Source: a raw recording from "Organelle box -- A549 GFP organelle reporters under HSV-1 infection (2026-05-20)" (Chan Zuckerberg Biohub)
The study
Live human A549 lung adenocarcinoma cells, each well carrying one GFP-tagged organelle marker, were left uninfected or given mCherry-tagged herpes simplex virus 1 (HSV-1) at MOI 3 and imaged by spinning-disk confocal every 3 h.

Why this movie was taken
It is one of 16 infected fields with this marker (9 uninfected fields come from well D2), collected as a survey of organelles during infection; it was not chosen for what it shows. Four panels of the same field: top left, GFP-MAP4 (microtubules), maximum projection that may not span the full cell depth; top right, label-free phase, one plane; bottom left, viral mCherry, which fills infected cells, one plane; bottom right, Hoechst (DNA), one plane. 8 frames at 0, 3, 6, 9, 12, 15, 18 and 21 h after virus was added; 0.349 µm per pixel. Fluorescence has fixed contrast and gamma 0.7, and the brightest parts can saturate. There is no correction for bleaching, drift or focus. Cells can move, divide or detach unseen between frames. Fields of one well may overlap and are not independent replicates.

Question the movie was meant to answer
Do the microtubule marker, cell shape, viral mCherry signal and Hoechst-stained DNA change over 21 h after virus is added, and if so when and in which cells?

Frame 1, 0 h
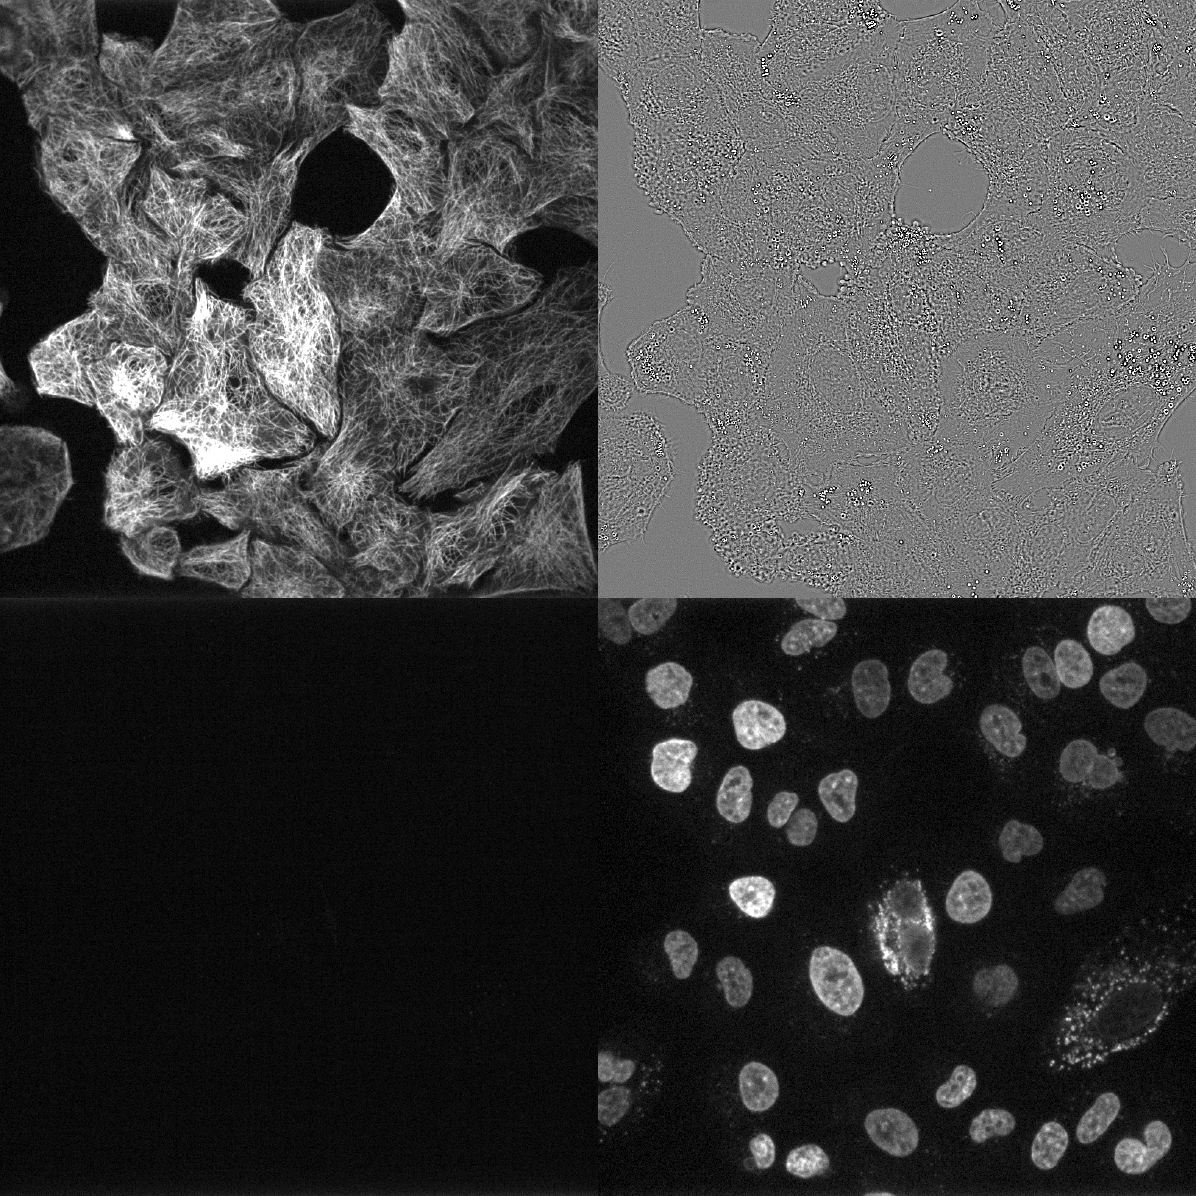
These A549 cells are a flat lung epithelial sheet whose microtubules act as scaffold and as tracks for organelle transport. MAP4 binds along the sides of microtubules, so GFP-MAP4 reports the polymer lattice and not free tubulin. In other work, incoming HSV-1 capsids ride dynein along these tracks to the nucleus, where viral DNA is transcribed and replicated; later, infected cells often rearrange their microtubules, marginate host chromatin and round up. The experiment asks whether and when that happens here, with mCherry reporting viral gene expression cell by cell.

At 0 h the cells look like an uninfected interphase culture. Long filaments fill them to their edges, some radiating from a focus near the nucleus, others running parallel in elongated cells. GFP brightness varies several-fold between neighbours, probably from uneven transgene expression. The cells are spread and in close contact around a few gaps, and none shows a clear mitotic spindle. Viral mCherry is at background, as expected before viral proteins accumulate, so this frame cannot tell which cells will become infected. Most nuclei are smooth ovals or lobed, with textured chromatin. A few cells carry cytoplasmic Hoechst-channel puncta, perhaps dye or autofluorescence in lysosomes; they precede any detectable viral expression, so they should not later be read as a viral effect.

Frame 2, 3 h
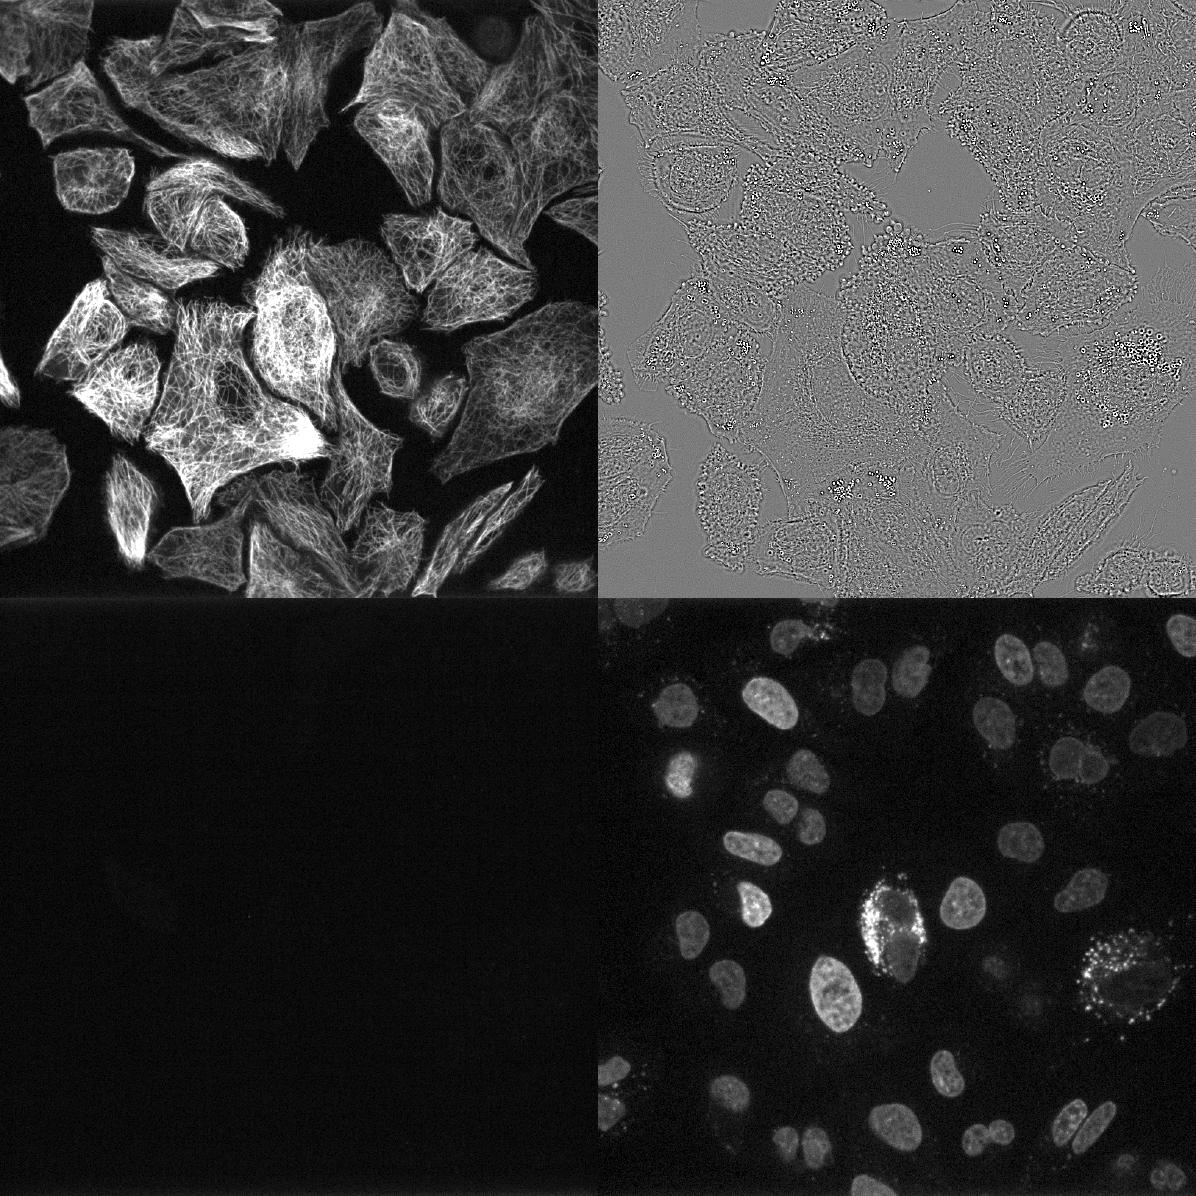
The cells have pulled inward and loosened from their neighbours. The near-continuous sheet has broken into separate angular, spindle-shaped or small rounded cells, and phase shows fine strands, probably retraction fibres, in some of the gaps. Because GFP-MAP4 still marks dense filaments, the lattice has been reshaped without being lost: arrays now bundle along elongated cells, curve around rounded ones, and leave a clear nuclear hollow in one bright cell. Actomyosin contraction and weakened adhesion are the likely drivers.

mCherry is at background in most cells, but a trace now fills a small spindle-shaped cell, and fainter traces fill an elongated cell at the upper edge and the broad dim-GFP cell. Viral expression is therefore just beginning in a few cells while retraction is field-wide. Uninfected fields imaged on the same schedule stay spread and joined over this interval, so shared culture or illumination does not explain the retraction. It is probably an early response to virus or to something else in the inoculum.

Most nuclei keep their oval shape and texture, though many look dimmer. Uninfected nuclei in good focus do not dim, so bleaching alone is unlikely. Two small neighbouring cells now stand where one faint nucleus lay, perhaps after an unseen division. Cytoplasmic puncta persist in the same cells, consistent with a pre-existing origin.

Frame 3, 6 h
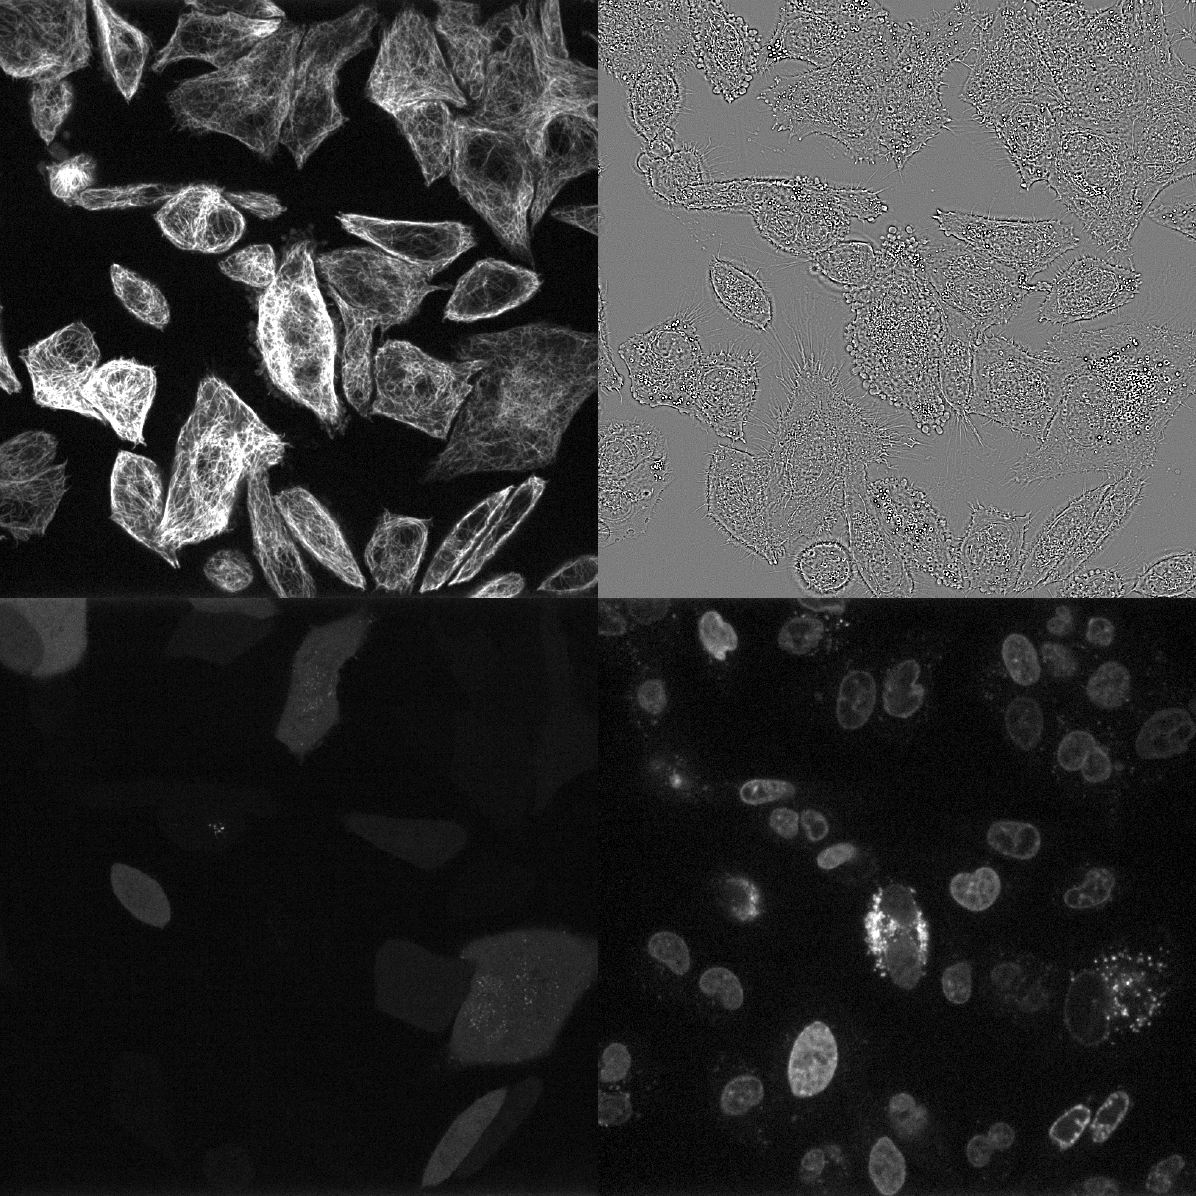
Viral gene expression has become obvious in a subset of cells, so infection is advancing unevenly. mCherry fills a large corner cell, the elongated cell at the upper edge, a small isolated spindle, the broad dim-GFP cell and one of a paired set of spindles, while others remain faint or at background. The isolated spindle, upper-edge cell and broad cell carried the first traces at 3 h. Unequal virus dose or entry time is a likely cause. mCherry puncta in the broad cell may be lysosomal or viral; this frame cannot tell.

Chromatin is moving to the nuclear edge: the paired spindle nuclei now have bright, beaded rims and darker interiors, consistent with viral replication compartments displacing host DNA. Similar rims appear in some cells with little mCherry, so reporter brightness does not rank infection stage. The very bright GFP cell with a large, evenly stained nucleus shows neither change.

Cells keep contracting, leaving retraction fibres. Microtubules persist but gather into cortical bundles around sparser interiors. One cell has collapsed into a compact, blebbing ball with diffuse Hoechst, possibly dying.

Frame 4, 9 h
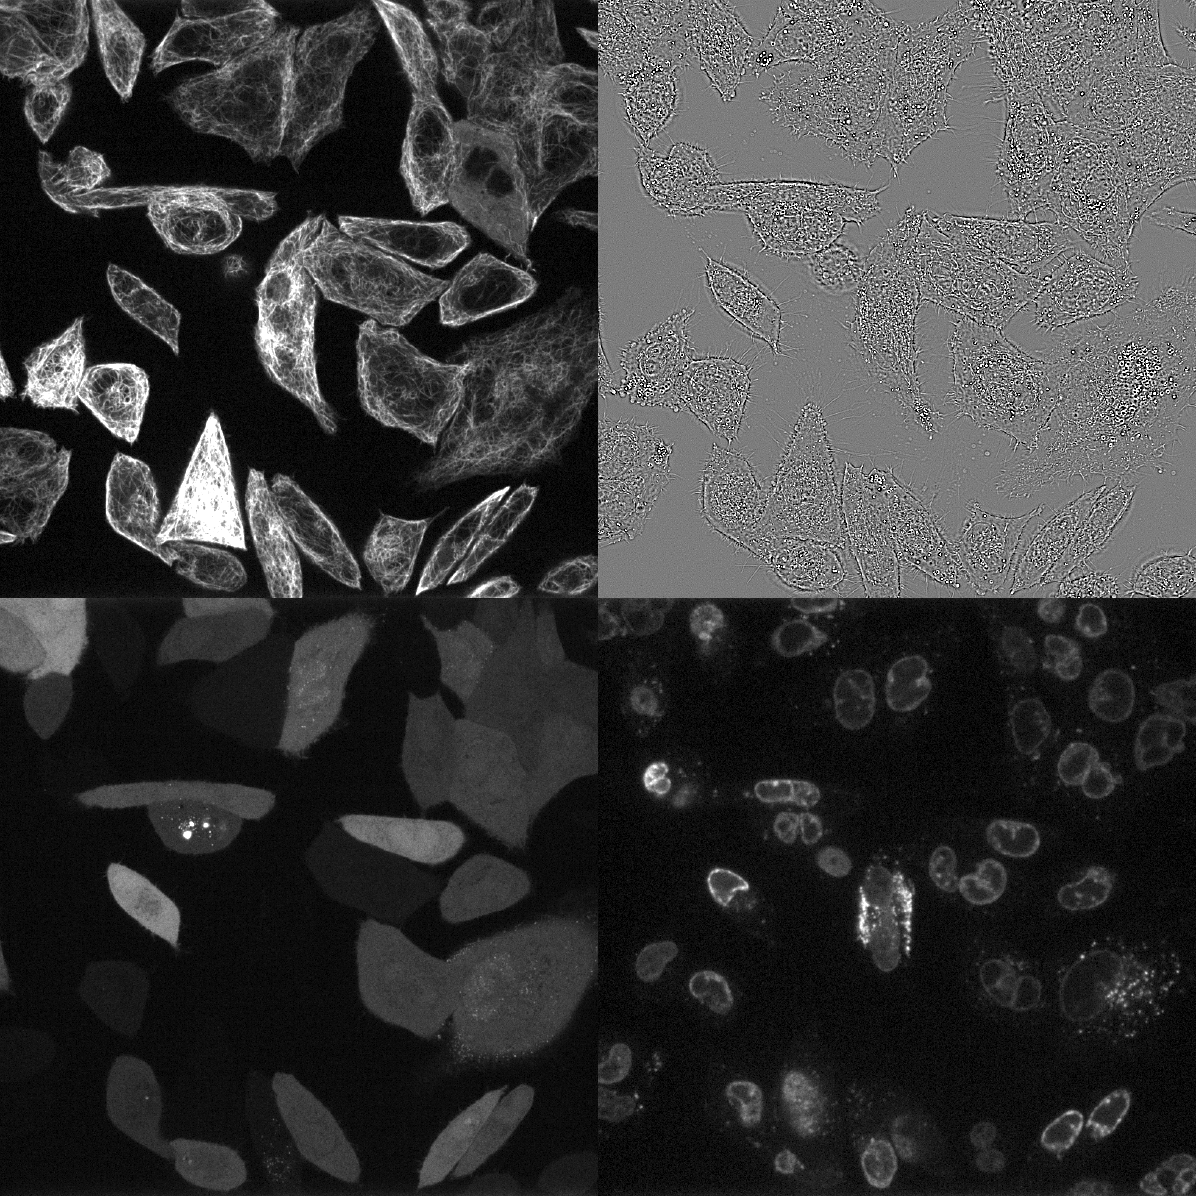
Viral gene expression has spread from a few cells to most of the sheet: mCherry now fills many neighbours that were at background at 6 h, weakly in the upper triangular cell, and has brightened in the isolated spindle. That spindle's chromatin now forms a sharp rim around a dark interior, and similar rims appear in many other nuclei, consistent with growing replication compartments. In a bright spindle right of centre, mCherry already stands out slightly in the nucleus. The very bright GFP cell stays near background although it has contracted into a dense triangle; its nucleus is too blurred to show whether it has a rim. The bright cell with perinuclear Hoechst puncta is also negative. Contraction therefore does not require detectable reporter.

Most infected cells keep peripheral microtubule bundles around sparse interiors. One mCherry-positive cell in the upper-right cluster has largely exchanged filaments for diffuse cytoplasmic GFP around dark nuclei, suggesting microtubule disassembly or MAP4 release.

Surface blebs on the bright central cell have disappeared, so that blebbing was reversible; uninfected sheets also have blebbing edge cells. The compact ball I called possibly dying now shows spread filaments, weakening that reading, although its Hoechst signal is bright and clumped.

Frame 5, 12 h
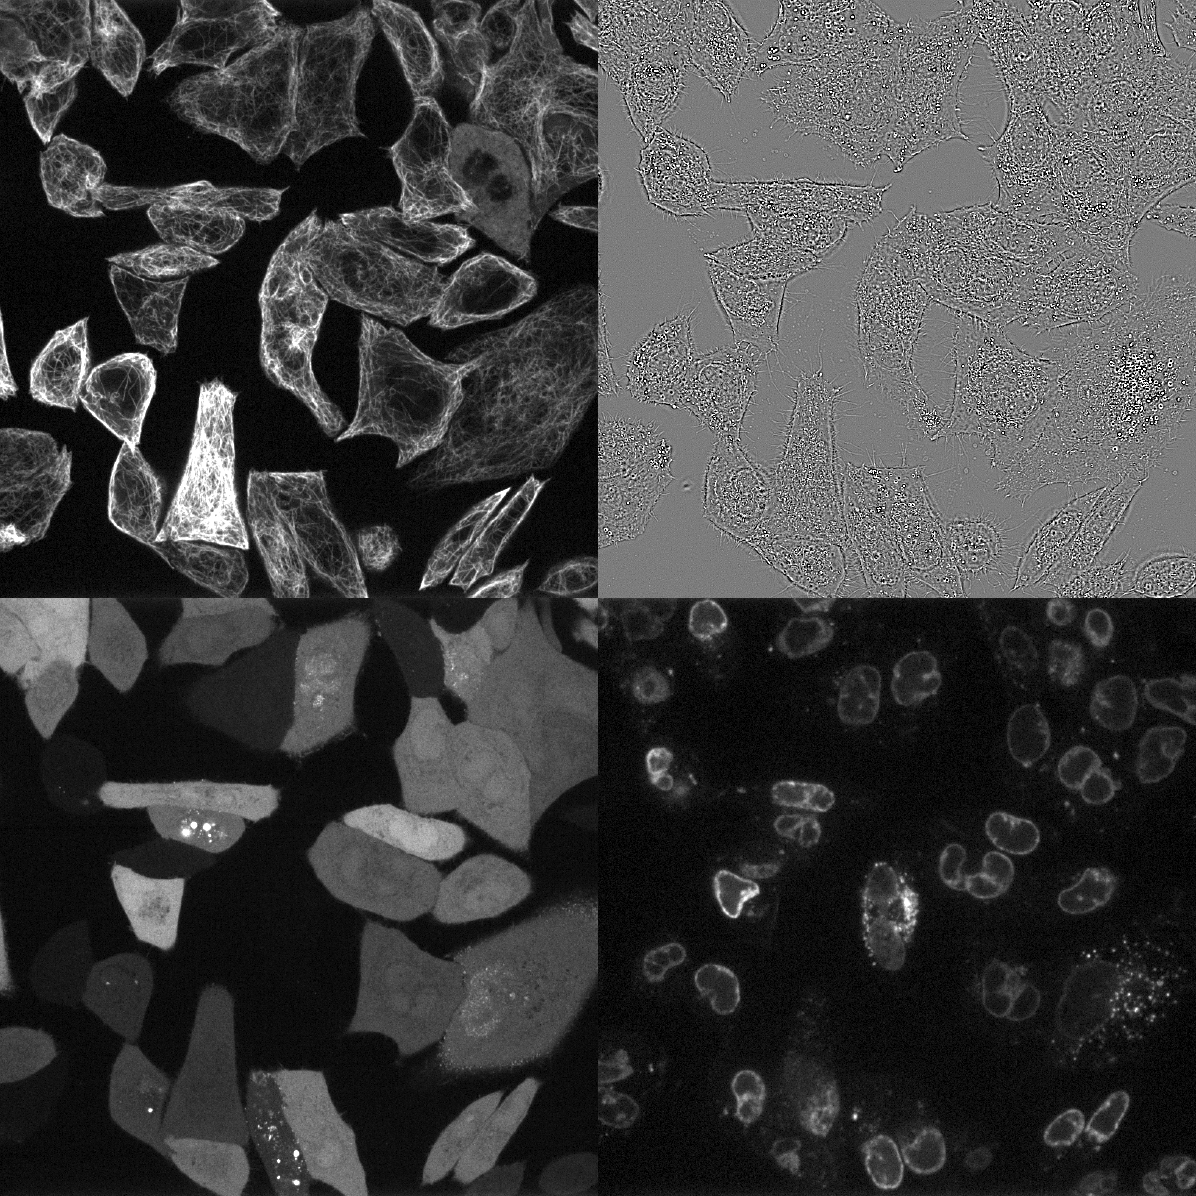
Viral gene expression is both intensifying in cells already positive and starting in late ones. The very bright GFP-MAP4 cell, near background at 9 h, now fills with mCherry; GFP bleed-through is unlikely because its equally bright GFP gave no such signal earlier. It was therefore delayed, not spared, though its blurred Hoechst shows no clear rim. Two more cells, the left member of the pair at left and the cell that has just spread beside the isolated spindle, are faintly positive. The bright crescent cell with Hoechst puncta stays near background. mCherry now stands out in the nuclei of several infected cells, and some of these nuclei have enlarged, so reporter is accumulating there, probably alongside viral replication.

Microtubules are reorganizing further: one cell left of centre exchanges a dense network for a cortical ring with a sparse interior as its mCherry rises. Only the diffuse-GFP cell has visibly lost its filaments, so that state remains exceptional.

Shape changes run both ways. The isolated spindle has broadened into a wedge and a small rounded cell has spread beside it, while an angular lower cell has become a ball; the last two have little mCherry, so rounding alone is a poor infection marker. mCherry puncta have enlarged in one dim cell, perhaps in lysosomes.

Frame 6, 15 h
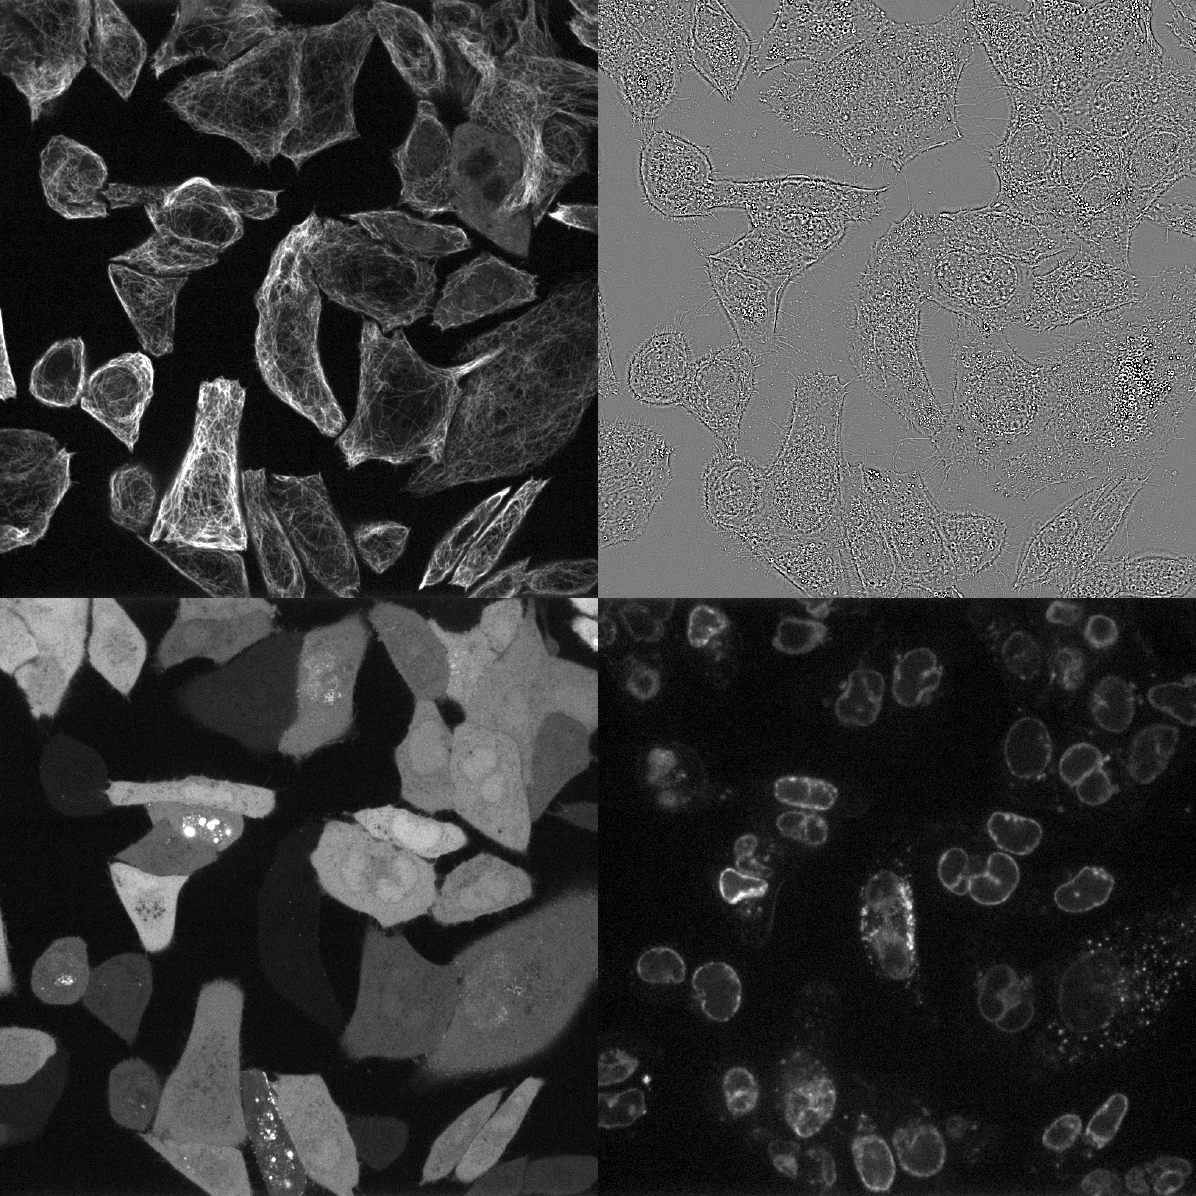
Viral expression is still recruiting late cells while it deepens in early ones. The cell beneath the one with large mCherry puncta and the left member of the pair at left, both only faint at 12 h, have brightened strongly, and the bright crescent cell, near background at 12 h, is now faintly positive. The triangular upper cell rises only slowly. In the broad cell right of centre, mCherry now stands out in the nuclear lobes, as it does in its spindle neighbour, consistent with reporter building up there. Infected nuclei are also swelling: in the right member of the left pair the Hoechst outline has grown from about 240 to 350 µm² since 12 h, which fits an expanding viral compartment; nuclear swelling is known from other HSV-1-infected cells [PMC6832731].

The very bright GFP-MAP4 cell is catching up: its mCherry rises, its lattice opens around the nucleus, and its chromatin is now patchy with bright clumps, though better focus may contribute. Chromatin remodelling thus probably follows its late onset.

Microtubules mostly persist. One infected oval cell has lost much of its cortical ring and become angular, but wholesale filament loss remains confined to the diffuse-GFP cell. The lower ball has partly respread, while an infected lens-shaped cell beside the very bright GFP cell has contracted, so rounding remains reversible and cell-specific.

